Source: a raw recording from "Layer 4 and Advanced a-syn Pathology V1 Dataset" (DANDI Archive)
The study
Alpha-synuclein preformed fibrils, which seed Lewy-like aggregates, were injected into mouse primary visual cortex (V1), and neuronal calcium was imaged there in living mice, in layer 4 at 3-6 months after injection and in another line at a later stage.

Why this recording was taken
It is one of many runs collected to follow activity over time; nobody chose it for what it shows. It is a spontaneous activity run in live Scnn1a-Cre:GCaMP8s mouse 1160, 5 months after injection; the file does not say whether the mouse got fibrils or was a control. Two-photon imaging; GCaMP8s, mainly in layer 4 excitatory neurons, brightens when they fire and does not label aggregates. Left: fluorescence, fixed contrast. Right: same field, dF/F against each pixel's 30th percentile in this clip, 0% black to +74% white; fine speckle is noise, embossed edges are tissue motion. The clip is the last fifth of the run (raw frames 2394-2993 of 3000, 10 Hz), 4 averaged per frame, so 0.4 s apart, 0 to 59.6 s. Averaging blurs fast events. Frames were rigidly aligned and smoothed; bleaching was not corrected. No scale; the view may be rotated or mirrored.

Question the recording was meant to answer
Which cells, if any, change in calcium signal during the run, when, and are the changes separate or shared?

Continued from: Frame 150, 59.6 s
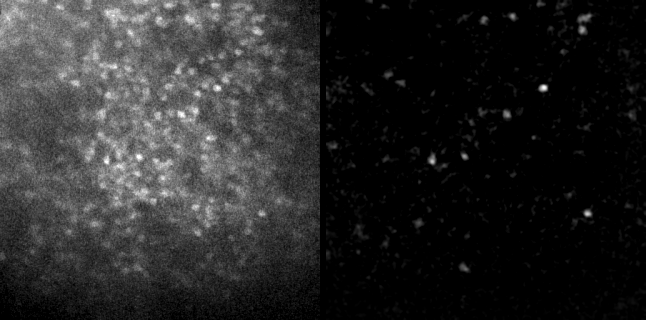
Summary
Excitatory neurons in mouse visual cortex, mainly layer 4, integrate thalamic and local recurrent input. Their spikes admit calcium, which brightens GCaMP8s until it is cleared. Through this minute of spontaneous activity the network stayed sparse, with typically about ten cells standing out at once, and kept changing its active members. Neurons in the lower cluster and upper flank rose partly together at 2.0-2.8 s, then activity spread to many cells by 8.0-9.2 s. Flank, lower-middle and upper-flank cells rose together at 12.0 s, and upper and flank cells followed to 19.6 s before quiet near 23.2 s. Two touching upper neurons rose in sequence at 23.6 and 24.0 s, and a mostly upper group became active at 32.8-36.8 s. A flank neuron dominated around 41.6 s, and widely spaced cells were recruited at 44.0-46.4 s. One mid-field neuron then stayed active or returned from 45.6 s to the end while others came and went. A diffuse signal rose and collapsed repeatedly. The tissue also moved in depth, most clearly around 7-13 s and at the end.

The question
The movie answers partly. Individual neurons clearly change: one upper neuron, close to the leader of 30.8 s, is bright at 16.8, 36.4 and 45.6 s, the lower-cluster neuron at 35.6 s, the mid-field neuron repeatedly after 45.6 s, and an upper and a lower-flank neuron at 59.6 s. Different sets stand out at different times, and several cells persist after the diffuse signal falls, so many changes are separate. Small groups rise together at 2.0-2.8, 44.0-44.4 and 59.2 s, but onsets are more clustered than independent timing predicts only at 6.8-8.8 and 12.0 s, when labelled bodies also went out of focus. Whether a common drive recruited those cells is therefore unresolved, and 0.4 s averaging hides onset order. Nothing here can be attributed to fibrils, since treatment is unknown.

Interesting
1. Some neurons return repeatedly: the upper neuron beside the leader is high at 16.8, 36.4 and 45.6 s, and the mid-field neuron rises at 45.6, 54.4 and 58.0 s. Cells typically took about 1.6 s to fall to half their peak, whereas this sensor fell to half in about 0.2 s in fly visual neurons (PMC10060165), so continued spiking probably shapes many episodes, though temperature, calcium load and averaging differ. Such cells may be more excitable or receive stronger input. Recurrence is fairly certain; its cause is not. Tracking motion-corrected traces across all runs, then recording membrane potential in recurrent and quiet cells, would test this.

2. Touching neurons sometimes become active within a sample of each other, as at 23.6-24.0 and 58.0 s, then decay unequally. Shared input or one exciting the other could link them. Confidence is low to moderate, since chance or optical spillover could also pair them. Comparing neuropil-corrected correlations with distance-matched shuffles, then stimulating one partner optically, would help.

3. The diffuse signal can fall by more than a tenth within 0.4 s while particular cells stay bright, as at 46.8 and 59.6 s. It changes by nearly the same fraction across the field, but fine structure changes only about 60% as much, so neither uniform illumination nor added neuropil signal alone fits. Blood-flow shadowing alone is also unlikely, since activity-independent fluorescence in mouse visual cortex changed by only about 1% on average at running onset (PMC12119086). Similar swings occur in another run of this mouse and in another mouse, so they are not peculiar to this clip. Confidence in the collapse is high, but low that it is neural. Pupil and running records plus a calcium-insensitive reference fluorophore would separate state changes from focus shifts.

